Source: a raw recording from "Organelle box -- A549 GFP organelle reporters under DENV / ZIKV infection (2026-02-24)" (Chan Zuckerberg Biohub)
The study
Live A549 human lung adenocarcinoma cells, each well carrying one GFP-tagged organelle marker, are imaged in 3D every 6 h on a spinning-disk confocal, with dengue virus, with Zika virus or uninfected (two control wells). The collection lets one organelle be compared across these conditions; other fields with this marker share layout, scale, frame spacing and fixed contrast.

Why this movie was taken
It is one of nine fields of the Zika virus well (D5), not selected for what it shows and possibly uneventful. Left: GFP-tagged RAB11A, a marker for recycling endosomes, as a maximum projection that may not span the cells' whole depth, gamma 0.7; the brightest parts can saturate. Right: label-free phase of the same field, one plane. Four frames, at 0, 6, 12 and 18 h after the first; 0.352 µm per pixel. Filming began a few hours after virus was added; exact delay and dose are not given. No channel reports which cells are infected. Cells can move, divide or detach unseen between frames. Bleaching, drift and focus are uncorrected. Fields of one well may overlap and are not independent replicates.

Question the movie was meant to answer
Do the amount and distribution of RAB11A signal, and the cells' appearance in phase, change over 18 h in a well given Zika virus, and if so how?

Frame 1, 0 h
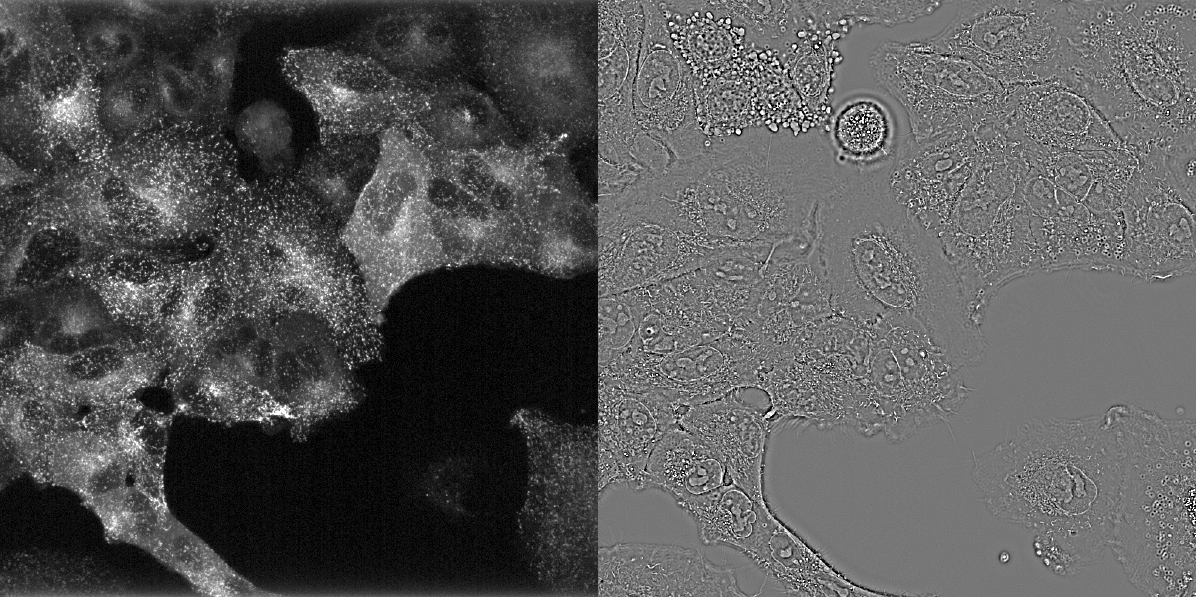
These A549 cells run their recycling pathway through RAB11A, a small GTPase that sits on membranes when GTP-bound and helps return internalised receptors and lipids to the plasma membrane. In many cell types its vesicles gather around the centrosome and travel along microtubules toward the periphery. Zika virus enters by endocytosis, replicates on remodelled ER and leaves by secretion, so infection could disturb this traffic; the series asks whether it does so over 18 h.

At this first time point the recycling system looks well dispersed. Most spread cells carry many separate RAB11A puncta reaching their margins, with denser hazy pools beside the nuclei, probably the pericentriolar recycling compartment. At one free edge of the sheet the marker packs into a bright patch, perhaps vesicles delivered to a protrusive or ruffling membrane. Marker level varies: one cell bordering the gap has a strong diffuse signal, suggesting a larger cytosolic RAB11A pool or higher expression, while a cell across it, touching a labelled neighbour, is almost unlabelled.

Phase shows mostly flat cells with intact nuclei and nucleoli. One cell is rounded, either in mitosis or detaching, and a small group is crowded with refractile vesicles or blebs. Uninfected wells of this experiment also hold rounded and vesicle-laden cells at this time, so neither identifies infection. With virus already added hours ago, this is not a pre-infection baseline.

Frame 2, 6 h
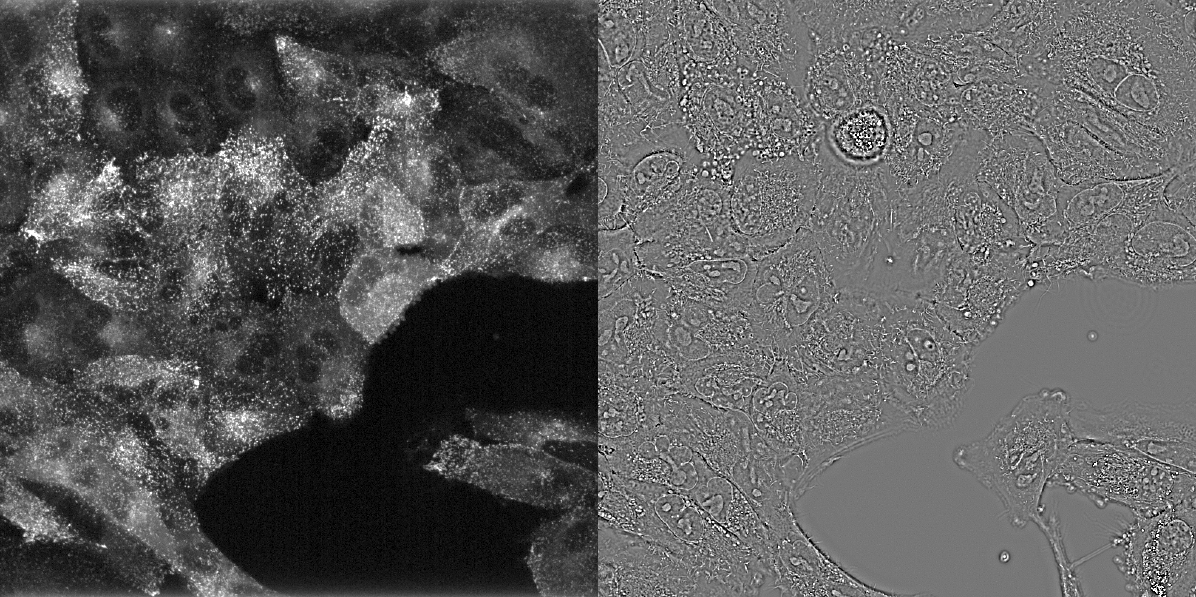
The cells have mainly moved and spread, while the recycling system keeps its dispersed layout. Neighbours have filled the cleft at the top of the sheet and the small hole near its lower edge, and the nearly unlabelled cell across the large gap has polarised, with a ruffled front and trailing tail. RAB11A still marks scattered puncta plus juxtanuclear pools. The dense free-edge patch is gone and others have appeared at different cell margins, as expected if vesicles follow shifting protrusions. Local brightening therefore probably reflects cells changing places more than altered trafficking, and total marker shows no clear shift: mean signal over labelled cells rises only about 5%.

Two compact, diffusely bright cells now lie where one elongated one was, perhaps after an unseen division. The vesicle-laden group looks flatter and less refractile, suggesting partial recovery if these are the same cells. A rounded cell remains in place; if it is the same one, six hours makes ordinary mitosis unlikely and favours arrest, dying or detachment. Its RAB11A cannot be judged, because the projection overlays it with brightly labelled neighbours that have moved in around it. No infection-specific change is evident.

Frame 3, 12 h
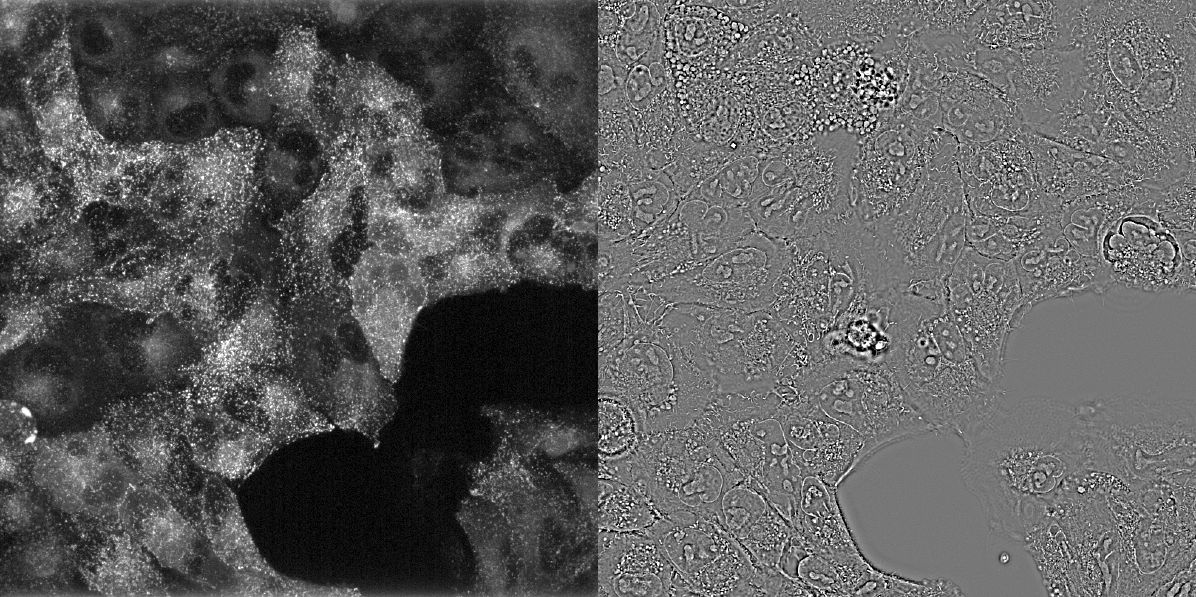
The sheet keeps closing its gap while its recycling system stays dispersed. The nearly unlabelled cell across the gap has apparently spread a broad, thin lamella that meets the sheet, dividing the opening in phase although it barely registers in RAB11A. Most labelled cells still hold scattered puncta and juxtanuclear pools, a strongly hazy cell still borders the gap, and the dense margin patches of 6 h have gone, which supports a transient link to protrusions.

A new kind of damage appears beside the gap: clear, smooth spaces ring the nucleus of one cell, which is pushed into lobes around a granular mass where the cell's RAB11A pool sits. A second cell low in the sheet has a smaller clear crescent against its nucleus. These are probably large vacuoles or swollen perinuclear compartments; the persisting nucleus argues against mitosis. Zika can cause ER-derived vacuolation [PMC6971992], but infection is not marked here.

At the left border a rounded cell carries two compact RAB11A-rich patches. In other dividing cells RAB11 endosomes gather at spindle poles, so mitosis is possible, but the patches lie at the rim and could be surface blebs.

The earlier rounded cell is gone from its place; a dark, vesicle-filled mass nearby and a compact remnant mid-sheet suggest some cells are dying. Vesicles near the top are prominent again, so the partial recovery suggested at 6 h now looks doubtful.

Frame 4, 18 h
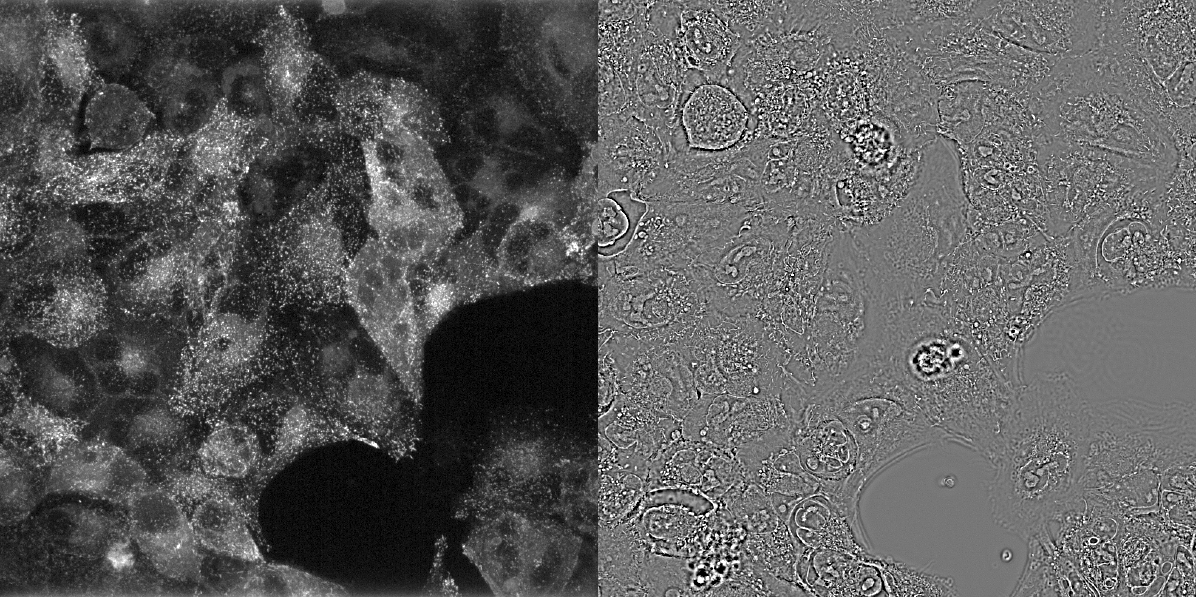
Clear perinuclear spaces are now more widespread, while the recycling system remains mostly dispersed. About five cells, at the left border, low in the sheet and beside the gap, have smooth, sharply rimmed crescents or halos against the nucleus; the largest is about 25 µm long and poor in RAB11A. Most are probably vacuoles, though some could be spaces left as cells retract. The cell ringed by such spaces at 12 h has lost most of them but keeps a lobed nucleus around its granular mass, so it was not dividing. Zika can cause ER-derived vacuoles [PMC6971992], and in infected A549 cells its replication vesicles often cluster on one side of the nucleus [PMC13288479], but nothing here marks virus.

RAB11A looks slightly dimmer and its puncta sparser across the central and left sheet, by roughly 7-10% in mean signal since 12 h. Cell movement and thinning, bleaching or focus could explain this as well as less membrane-bound RAB11A. Two neighbouring cells beside the gap hold a strong, even haze, continuing the diffuse state seen there from the start. A dense patch again lines a free margin, supporting transient delivery to active edges.

Another cell has rounded in the upper sheet without a strong RAB11A focus. The vesicle-laden material at the top has become more compact, and a new vesicle-filled cluster lies low in the sheet, consistent with continuing stress or death. The open gap keeps shrinking.

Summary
RAB11A, a small GTPase, helps return endocytosed cargo to the plasma membrane on vesicles that, in many cells, gather near the centrosome and move along microtubules. Throughout, most labelled A549 cells kept this layout: scattered puncta plus a juxtanuclear pool. At 0 h and 6 h RAB11A was also packed along a few cell margins; those patches were gone at 12 h, and a smaller one lined a free margin at 18 h. This is what brief vesicle delivery to active edges would look like. Meanwhile the sheet closed its cleft and its large gap shrank to roughly half its area in view, divided by 12 h by a thin lamella apparently spread by a nearly unlabelled cell. The clearest late change is in phase: smooth, clear spaces appeared against the nuclei of two cells at 12 h and about five at 18 h, in places with the nucleus pushed into lobes around a granular mass. One cell stayed rounded from 0 to 6 h and was then gone from its place, and vesicle-filled masses suggesting death lay in the sheet at 12 and 18 h. The hazy cells at 18 h continue a diffuse state visible from 0 h, so they are not evidence for a late shift to cytosol.

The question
Partly. RAB11A distribution did not change uniformly: puncta and juxtanuclear pools persist in all four frames, and only the margin patches come and go. Mean RAB11A over labelled cells rose about 5% by 6 h and ended about 3% below its start. Three uninfected fields fell about 5-7% or 10% over the same 18 h, so the slight late dimming is no sign of infection; saturation makes these figures approximate. In phase, cell appearance did change: most cells stay flat, but perinuclear clear spaces emerge at 12 and 18 h. Two other fields of this Zika well show them at 18 h, some more strongly, while nothing comparable was seen in the three uninfected fields then. Zika can cause ER-derived vacuolation [PMC6971992], so an infection effect is plausible. It is not shown: infected cells are unmarked, the first frame is not a pre-infection baseline, and fields of one well are not independent. Rounded and vesicle-laden cells also occur in uninfected wells and are not informative alone.

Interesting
1. Perinuclear clear spaces arise between 6 and 12 h and spread by 18 h, and in one cell they shrank while it survived. They may be virus-induced ER vacuoles, though some could be retraction spaces between cells. The granular masses indenting nuclei recall the one-sided replication-vesicle clusters reported in Zika-infected A549 cells [PMC13288479], but could be the normal centrosomal region. Moderately likely. Image every few minutes with an ER-lumen marker and viral-antigen staining, in infected and control wells.

2. A diffuse RAB11A state persists in all four frames, perhaps through a division. Higher expression may exceed what membranes can hold, leaving more in the cytosol. Moderately likely; lineage is uncertain. Track at short intervals, then compare total and membrane-bound RAB11A.

3. Dim cells often show one juxtanuclear focus and few peripheral puncta (12 and 18 h), while bright neighbours carry many. Vesicle distribution may depend on marker level, or peripheral puncta may fall below detection. The pattern is fairly clear, its cause not. Compare with endogenous RAB11A staining and a centrosome marker.

4. The vesicle-filled cluster low in the sheet at 18 h coincides with a compact bright RAB11A spot, unlike the two other masses. Dying cells may retain recycling membrane early, or a neighbour may be engulfing debris. Low confidence, from one example. Add death-dye and caspase labels.

